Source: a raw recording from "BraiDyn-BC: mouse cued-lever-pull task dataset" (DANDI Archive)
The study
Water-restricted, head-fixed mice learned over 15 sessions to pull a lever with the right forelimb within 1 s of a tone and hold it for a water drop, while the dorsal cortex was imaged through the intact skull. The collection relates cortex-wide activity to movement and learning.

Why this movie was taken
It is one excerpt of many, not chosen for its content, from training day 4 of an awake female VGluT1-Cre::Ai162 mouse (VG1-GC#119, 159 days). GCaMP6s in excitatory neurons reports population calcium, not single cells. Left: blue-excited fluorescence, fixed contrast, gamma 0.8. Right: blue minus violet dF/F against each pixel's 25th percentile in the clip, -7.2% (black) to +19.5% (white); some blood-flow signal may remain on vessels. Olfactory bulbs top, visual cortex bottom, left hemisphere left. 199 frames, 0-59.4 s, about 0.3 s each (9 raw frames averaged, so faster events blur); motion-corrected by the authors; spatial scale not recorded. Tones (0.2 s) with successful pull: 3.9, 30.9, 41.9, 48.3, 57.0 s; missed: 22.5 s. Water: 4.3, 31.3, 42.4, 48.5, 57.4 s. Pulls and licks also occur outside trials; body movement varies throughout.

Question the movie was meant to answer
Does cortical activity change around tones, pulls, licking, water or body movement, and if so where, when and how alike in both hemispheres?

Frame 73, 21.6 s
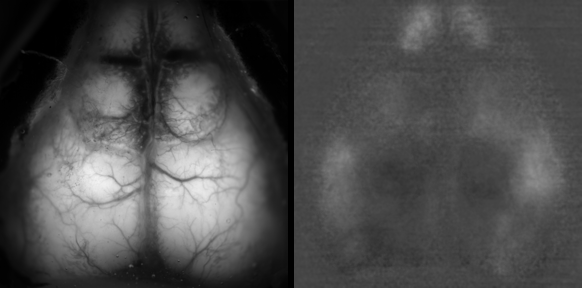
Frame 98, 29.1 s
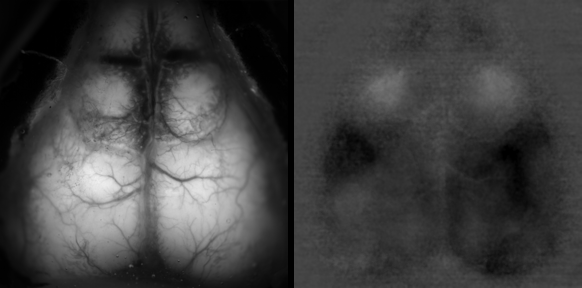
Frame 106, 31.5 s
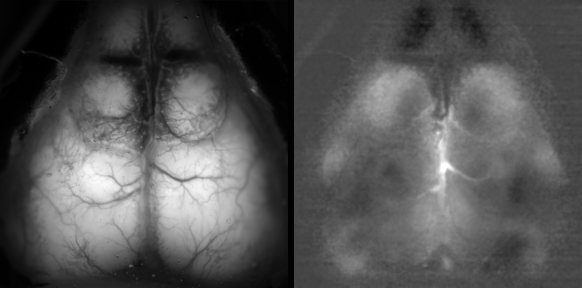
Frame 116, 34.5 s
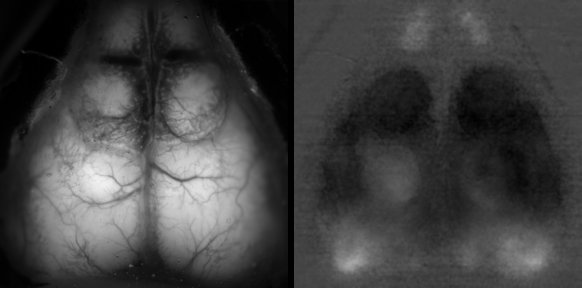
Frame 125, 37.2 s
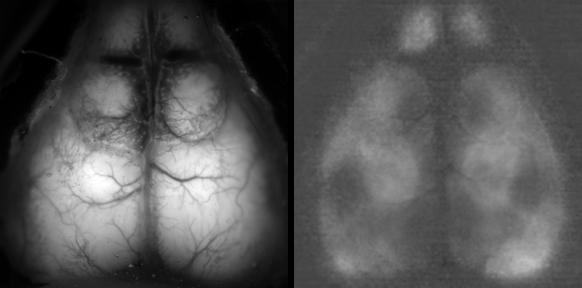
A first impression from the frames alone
Frontal motor cortex ignites on both sides before the tone while limb and visual cortex sink to deep lows. Seen: paired frontal foci emerge at 28.8-29.1 s, spread by 30.3 s into broad frontal and medial activity, and (notes) peak at about 10-11% in anterolateral cortex at 30.6 s, before the 30.9 s tone. Limb and posterior visual cortex are far below baseline at 30.3 s. Logs: no pull or lick between 27.4 and 31.3 s. Known: anterolateral motor cortex carries preparatory licking activity in other mice. Inference: this may be reward anticipation, active withholding, or an attempted lick that missed the sensor. Shared arousal alone would not readily raise the front and lower the back together. It is one event, and blood signal could deepen the lows.

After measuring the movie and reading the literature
Frontal lick-area flare just before the tone
In one mouse, about 0.3 seconds before a "go" tone and after three seconds of waiting, a frontal cortex area active during licking briefly lit up on both sides while touch and visual areas stayed at their resting lows; five such flares without recorded action appeared in 4 of 6 recordings, but before only 4 of 24 tones, and their cause is untested.

The cause of this event cannot be tested here: the session has no face video, and the raw lever and load-cell traces were not supplied. What follows separates what is seen from what is inferred.

Seen. A mouse has waited three seconds since its last pull. Limb and visual cortex have sunk to resting lows. Two frontal patches rise slowly from 28.8 s, medial frontal cortex peaks at 30.0 s, and then within 0.3 s anterolateral frontal cortex jumps on both sides from about 3.4% to 12.3%. The tone is at 30.9 s; the first logged pull and lick are at 31.3 s. The jump is the clip's largest, 5.2 SD, and equally present in blue alone (11.7%). Averaging nine frames blurs its timing but cannot create it. Blood correction deepens the limb lows by about a third, and the clip-based baseline partly sets their depth.

The lows are ordinary: they occur in other still stretches without a flare, and front-minus-limb contrast did not differ before tones in any of six versions (p=0.16-0.83). The first reader's front/back opposition is therefore not a signature. The focal flare is what remains.

It recurs, sparsely. Five flares with low limb cortex and no logged action within 0.4 s appear in 4 of 6 movies, from 3 of 4 mice, yet only 4 of 24 tones follow one within 2 s. Against a tone link, mouse #54 had a flare 2.8 s before a tone, and three others began at or beside pulls far from tones. Frontal signal late in a wait is modestly higher when a tone comes next (+1.55 points, 14 v 30 periods, p=0.004; p=0.008 without this event), but narrower windows give p=0.03-0.05, the test was post hoc, and comparison waits end in self-started action.

Inferred. The site prefers licking to pulling in 5 of 6 movies, though in mouse #54 a pull without a lick gave a 12% flare. I favour a small unlogged movement (about 50%, mostly tongue or jaw) over preparation without movement (about 32%).

One tempting proof failed. A residual image shift resembling lick bouts tracks the bias that uneven calcium brightness puts on rigid registration (r=0.79-0.86), so it cannot show movement.

The source paper does not describe the event in the parts I read. The nearest opened paper, PMC6859494, already links pre-stimulus orofacial cortex to small jaw movements without spout contact. What is left is a wide-field example in a lever task: a new case of a known kind. Tongue, jaw and paw tracking in sessions with video, aligned to flares and to long waits without tones, would decide it.

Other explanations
1) Unlogged tongue/jaw movement or missed lick (about 40%). For: abrupt, focal, lick-active site; jaw movement without spout contact goes with tjM1 activity in other mice (PMC6859494). Against: no limb or whole-cortex spread as in logged bouts; no video.
2) Motor anticipation without movement (about 32%). For: predictable wait, modest pre-tone excess. Against: one-frame jump and partial fall before the tone is unlike a ramp; 4 of 24 tones.
3) Lever movement below threshold (about 10%). For: three flares with low limb begin at or beside a pull without a lick. Against: none logged here; lever trace unavailable.
4) Spontaneous flare unrelated to task (about 12%). For: other3 24.3 s and other5 2.1 s are 2.8 and 1.8 s before tones. Against: pre-tone excess.
5) Active withholding (about 3%). Nothing separates it from 2; limb lows occur without flares.
6) Tone response through timing error (about 2%). The other6 flare at 37.8 s overlaps its tone; the 36.6 s one does not.
7) Artefact of blood, motion, averaging or excerpting (about 1%). Blue-only flare is equally large; a shift of about 0.1 px does not make a smooth bilateral focus. The depth of the lows, unlike the flare, does depend on baseline and correction.
Generic stillness alone explains the posterior lows.

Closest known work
Nearest, PMC6859494 (opened in passages): tjM1 activity before the stimulus, with no tongue-spout contact, predicts lick direction and goes with small preparatory jaw movements. Same: orofacial frontal activity in the wait without sensor contact. Differs: two-photon, whisker-cued licking, no cortex-wide view. Left as new: only the wide-field picture of a discrete bilateral flare over low limb/visual cortex in a lever task, 5 events.
PMC8285666 (opened in passages): wide-field delayed-lick task; most delay activity follows preparatory tongue/jaw movement except a local ALM component. Same: focal ALM preparation. Differs: after a cue.
PMC9671502 (opened in passages): self-initiated lever pull, 3 s lockout; a negative phase seconds before the pull, limb cortex most informative. Same: wait, lever, pre-movement lows. Differs: uncued; no flare in passages read.
PMC7332290 (opened in passages): wide-field ALM signal tracks tongue movement and contributes most to decoding correct, late and early licks. Differs: trial-averaged, cued.
PMC6693889 (abstract only): ALM preparatory activity before reward. Differs: not wide-field.

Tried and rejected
(1) Residual brain shift as a lick/jaw detector. Vertical shift rose to 0.08-0.09 px at 30.3-30.6 s, as in lick bouts. Rejected: it also occurs at 41.1-41.4 s with no flare, and a simulation shows uneven calcium brightness alone biases rigid registration the same way (0.03-0.05 px, about half the measured shift); predicted bias correlates with measured shift at r=0.79-0.86 in five movies. A real movement part is neither shown nor excluded. It also failed to separate licks in three movies (AUC 0.45-0.58).
(2) Thin edge lines at frames 102-103 as movement: rejected for the same reason.
(3) Front/back opposition as a pre-tone signature: not supported in six versions (p=0.16-0.83).
(4) Template search over frame-to-frame change: outside the main event only other6 37.8 s (0.88) and other5 2.1 s (0.76) exceeded 0.75 among the top-ranked frames. Lower matches include other5 54.9 s (0.71) and other2 42.3 s (0.69), both 0.3-0.5 s before self-started action and far from tones, with ALM only 2.6% and 0.2%.
(5) Per-movie means: pre-tone ALM exceeds other still frames in 5 of 6 movies, not in other5.
(6) One further literature search was refused, allowance spent.

